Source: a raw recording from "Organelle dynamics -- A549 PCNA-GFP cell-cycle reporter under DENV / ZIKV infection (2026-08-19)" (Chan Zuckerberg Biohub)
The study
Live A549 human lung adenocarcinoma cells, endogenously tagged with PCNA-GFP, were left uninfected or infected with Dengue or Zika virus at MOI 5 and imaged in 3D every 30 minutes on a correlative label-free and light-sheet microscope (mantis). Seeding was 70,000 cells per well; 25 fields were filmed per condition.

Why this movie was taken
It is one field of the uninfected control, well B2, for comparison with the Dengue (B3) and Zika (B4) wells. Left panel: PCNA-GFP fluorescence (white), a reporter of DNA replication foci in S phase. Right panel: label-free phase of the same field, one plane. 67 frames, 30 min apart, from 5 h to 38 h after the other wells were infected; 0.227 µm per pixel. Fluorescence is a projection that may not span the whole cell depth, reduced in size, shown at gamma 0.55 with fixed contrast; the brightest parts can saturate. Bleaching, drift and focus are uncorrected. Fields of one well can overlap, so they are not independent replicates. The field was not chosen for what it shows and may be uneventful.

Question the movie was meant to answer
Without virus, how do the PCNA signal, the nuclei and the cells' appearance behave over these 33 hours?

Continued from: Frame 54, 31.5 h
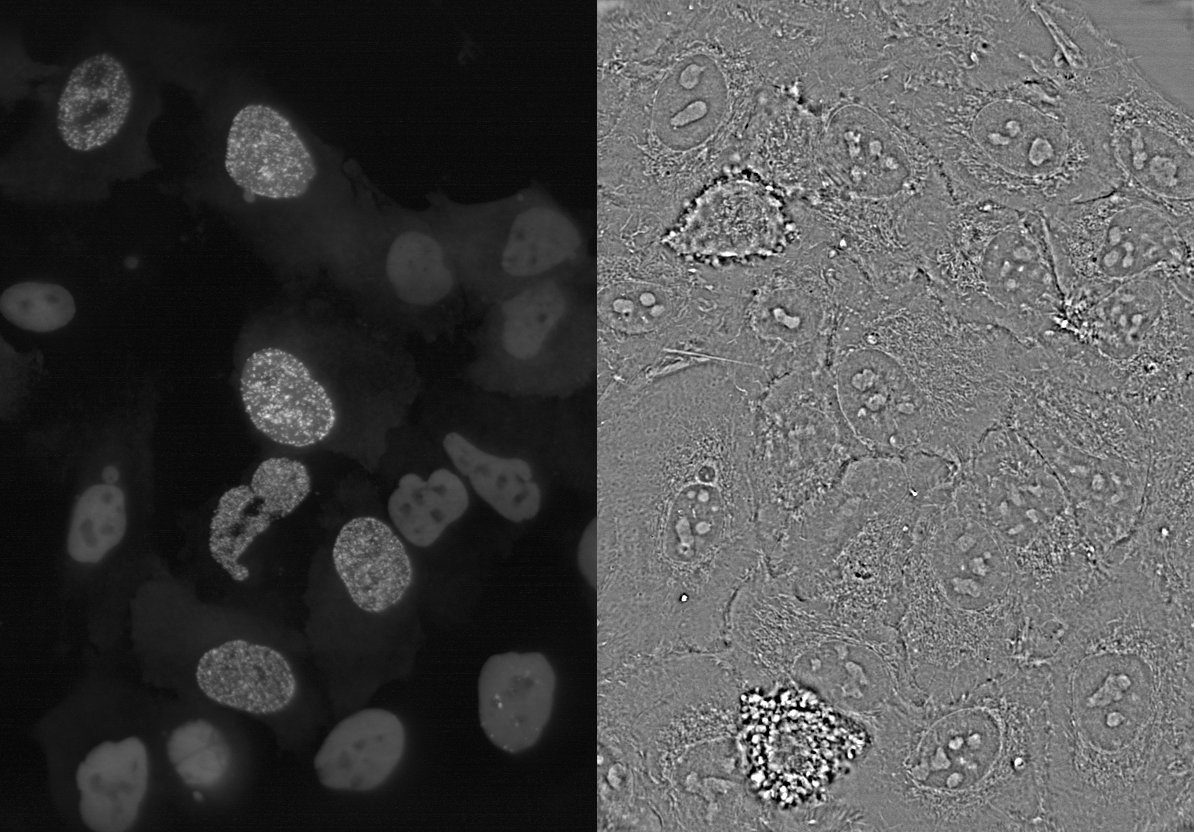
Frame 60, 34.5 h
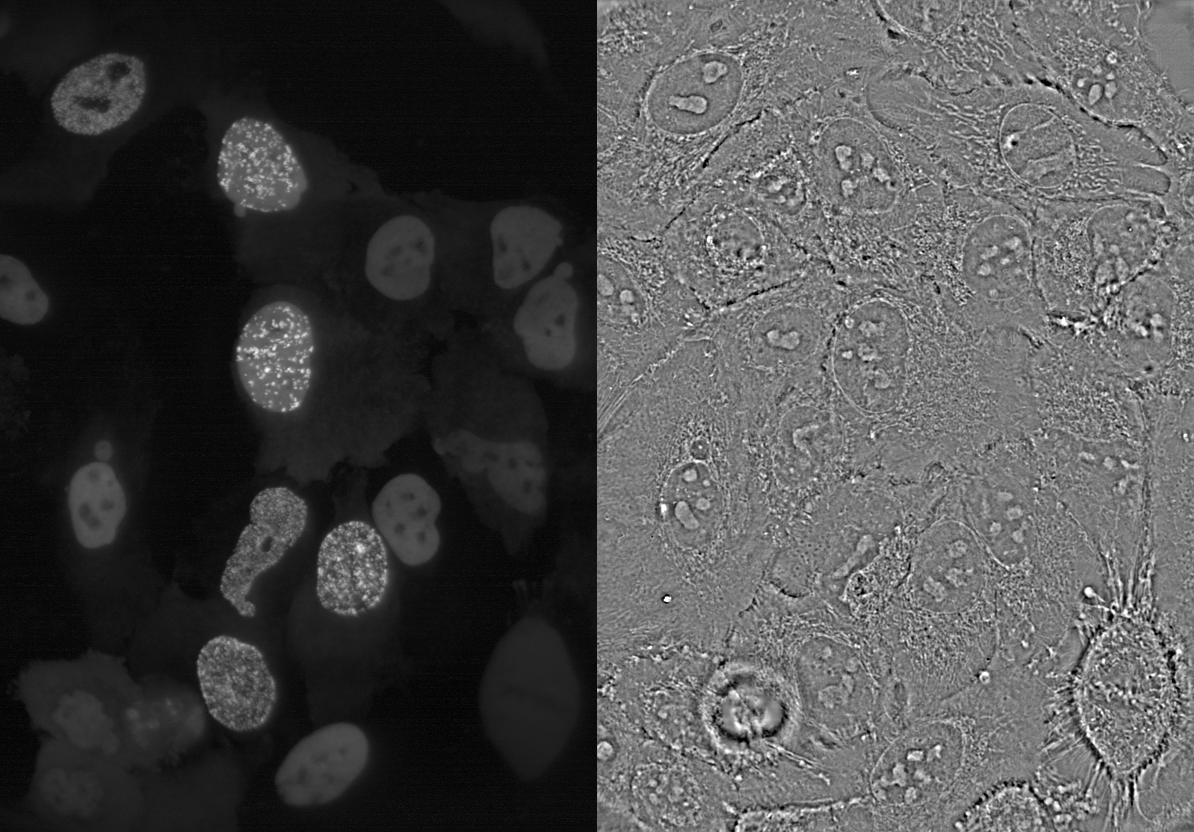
The dying cell completes a death that fits apoptosis. By 32.0 h its PCNA mass has broken into several bodies, and a blebbed fragment separates at 32.5 h. By 33.5 h the blebbing gives way to a compact, rounded remnant with dimmer PCNA bodies; protein may leak out, or the remnant may be lifting out of the imaged depth.

Two neighbours leave G2. The bottom-left cell rounds with PCNA diluted through it at 33.5 h, about 3.5 h after its last foci, and by 34.5 h probable daughters show faint nuclei. It was born near 7 h, so one whole cycle took about 27 h. The lower right nucleus loses its last dots by 32.0 h, and by 34.5 h PCNA fills a spindle-shaped cell on retraction fibres with a thin plate, so its envelope has broken down after about 2.5 h of G2. The nucleus between them remains in G2.

The elongated G1 nucleus right of centre leaks. Between 31.5 and 34.0 h its PCNA falls by about 40% while the cytoplasm brightens by about half, without rounding and with nucleoli still visible. This opposite change favours envelope rupture over defocus, although failed import could contribute.

The central nucleus gathers PCNA into fewer, brighter clusters, reaching late S some 26 h after its first foci, while the multinucleate cell keeps fine foci.

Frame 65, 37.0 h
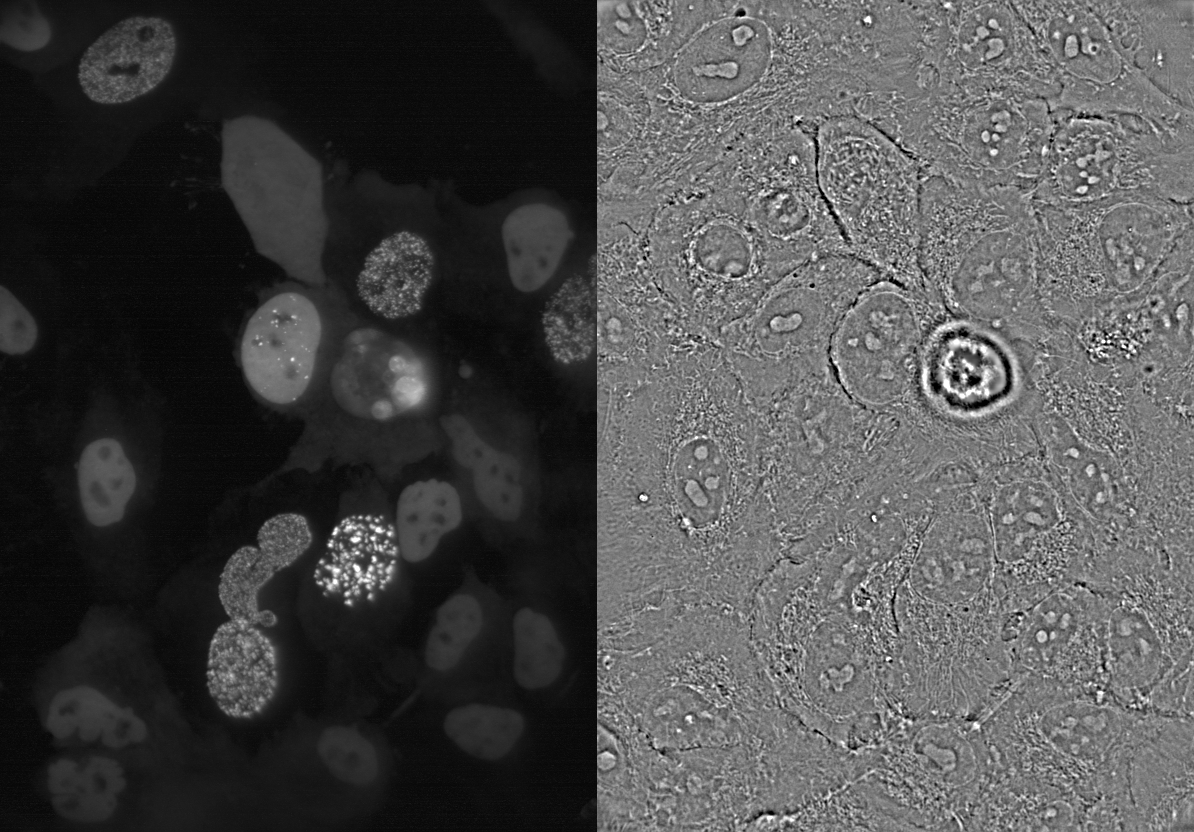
The uppermost nucleus along the midline goes from replication to mitosis with almost no G2. Its late-S foci thin out through 35.5 h and are gone by 36.0 h. Its nucleolar holes and phase nucleoli are still visible, though softer, at 36.5 h, and by 37.0 h PCNA fills a still-angular cell, so the envelope has broken down. G2 thus ran from about 1 h to 6.5 h or more in this field. This cell began S at about 10.5 h, so its S phase lasted about 25 h against 14 to 16.5 h in most neighbours; slow replication did not bring a long G2.

Below it, the central nucleus keeps a few dots, many beside nucleolar holes, probably late-replicating heterochromatin. The lower nucleus beside the multinucleate cell gathers much larger clusters, entering late S. Two smooth nuclei at the right, sisters from the 29.0 h division, fill with foci by 37.0 h, starting S about 8 h after birth and within half an hour of each other.

The lower right cell divides by 35.0 h and its G2 neighbour by 35.5 h; their daughters rebuild PCNA-importing nuclei. At least one untagged cell also divides. The elongated dim nucleus regains much of its signal, favouring transient rupture that has resealed, as described for interphase ruptures elsewhere (PMC8657813).

A rounded corpse, probably the apoptotic remnant now detached, drifts across the cells. Its PCNA bodies are bright again, so its earlier dimness was probably depth rather than protein loss.

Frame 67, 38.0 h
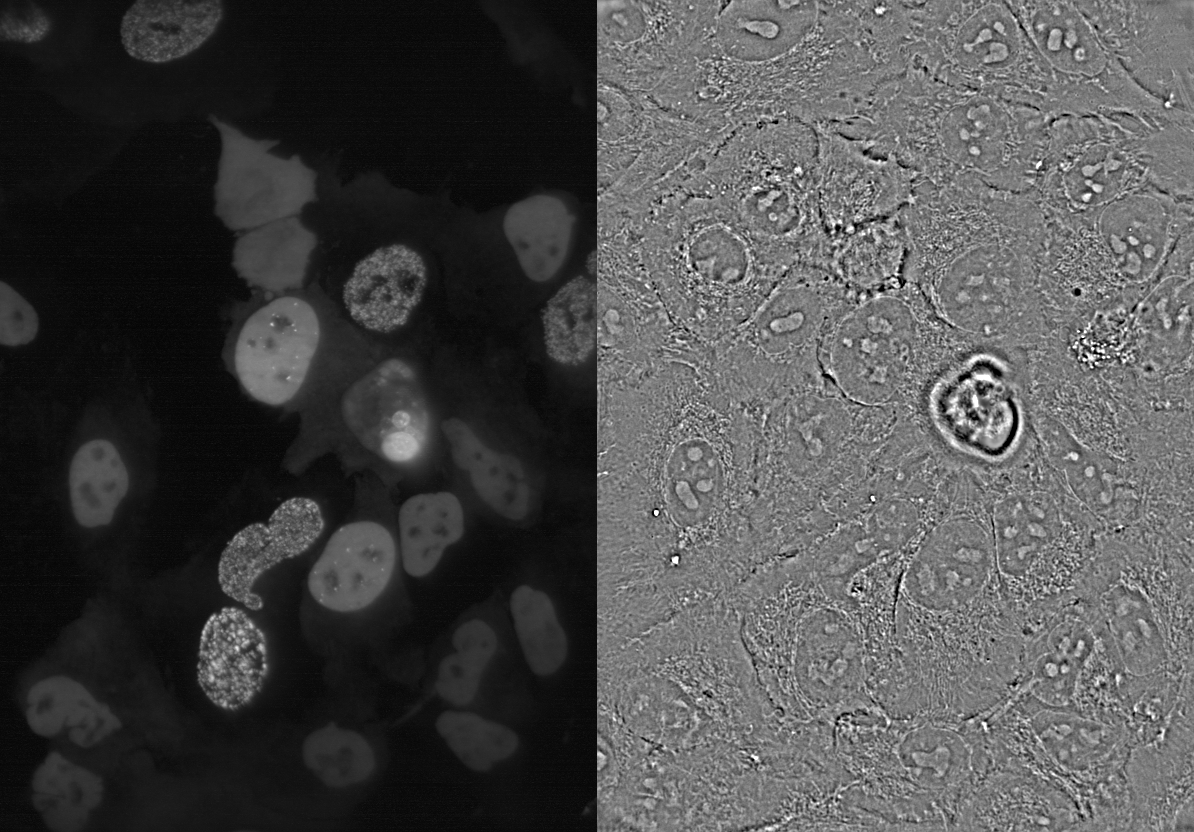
The nucleus beside the multinucleate cell finishes replicating. Its many large late-S foci drop to scattered clusters by 37.5 h and a few faint dots by 38.0 h, while PCNA refills the nucleoplasm and reveals nucleolar holes. This again fits rapid clamp unloading as the last heterochromatin domains finish, about 18.5 h after it entered S. The central nucleus is far slower, still keeping a few weak dots beside its nucleolar holes 30 h after its first foci, so the pace of S phase varies widely between cells.

The mitotic cell at the midline contracts, blebs and divides. By 38.0 h two angular daughters are respreading, with PCNA still cell-wide and no clear nuclei, so PCNA import has not visibly resumed. A nucleus at the upper left edge turns speckled, probably entering S. The multinucleate cell still carries fine foci, 10 h after entry.

The corpse keeps bright, bounded PCNA bodies. Overall, this uninfected field ends as it began: asynchronous and proliferating, with variable S phase and G2 and occasional death.

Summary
These A549 cells cycle asynchronously, and PCNA shows each cell's stage by where it is held. In G1, PCNA is diffuse in small, dim nuclei. At S-phase entry, clamps load at many sites within about 0.5 to 1 h (upper nucleus, 9.5 to 10.5 h). Foci then coarsen over many hours into a few large late clusters, and PCNA disperses through the nucleoplasm as the last clamps unload (left-edge nucleus, 10.5 to 12 h). Five nuclei followed through S took about 14 to 18.5 h; a sixth took about 25 h, and a seventh was barely finishing after 30 h.

G1 lasted from about 4 h to at least 12 h, and G2 from about 1 h to 6.5 h after most foci were lost. Nucleoli then fade, the envelope breaks down and PCNA floods the rounding cell. Daughters usually begin re-importing it within about 0.5 to 1.5 h. Three cells followed from birth to their own mitosis took about 27 to 29.5 h. Divisions recur from 6 h to 38 h, and cells close most of the bare substrate. A multinucleate cell began replicating at 27 to 28 h. One replicating, probably binucleate cell died, apparently by apoptosis, at 31 to 33.5 h.

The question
The movie answers it clearly for this field, but only partly for uninfected cells in general. Without virus, PCNA alternates between diffuse, focal and cell-wide states (5, 10.5, 19.5, 28 and 38 h), with no shared arrest or synchrony. Nuclei and their PCNA signal grow toward G2; one tracked nucleus about doubled in area. Nucleoli vanish and return around mitosis (25 to 28 h). Cells stay mostly flat, rounding to divide. Blebbing, vesicles, lobed or paired nuclei, cell-wide PCNA, prolonged S phase and death also occur here, so none is specific to infection.

The limits are few complete cycles in one field, untagged cells whose cycle PCNA cannot report, cells crossing the edges, and uncorrected focus and bleaching. Death rate cannot be measured. Seven complete S phases in two other fields of the same well lasted 13.5 to 19.5 h, so slow replication is not peculiar to this field.

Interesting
1. Two cells with more than one nucleus took different paths. The vesicle-packed cell gathered several PCNA-rich bodies into a curved nucleus and loaded foci in its lobes together at 27 to 28 h. A probably binucleate cell, formed at 12 h, started both nuclei together at 16 h and died in S at 31 h. Shared replication timing is well supported; failed mitosis or cytokinesis as the origin is not proven. Test: film chromatin and membrane from before mitosis, with p53 and p21 readouts and DNA content.

2. S phase is long and uneven. In HeLa cells with a PCNA marker it averaged 7.2 h, and low-dose hydroxyurea lengthened it to 16 to 20 h (PMC3447815). Replication stress from light or the tag, extra DNA, or a trait of this line could explain the slow cells. The slowest cell to divide had one of the shortest G2 phases, so G2 did not simply follow S. I am sure of the variation, not its cause. Test: compare light doses and untagged cells by EdU pulse-chase, with DNA content, 53BP1 and ATR or WEE1 inhibition.

3. Several daughters built lobed nuclei, some with probable micronuclei. An elongated one, born at 26 h, lost about 40% of its PCNA signal between 31.5 and 34 h while its cytoplasm brightened, then recovered much of it by 37 h. Transient envelope rupture fits better than defocus; a link to missegregation is a guess. Test: add an NLS reporter, cGAS or BAF, and lamin staining.

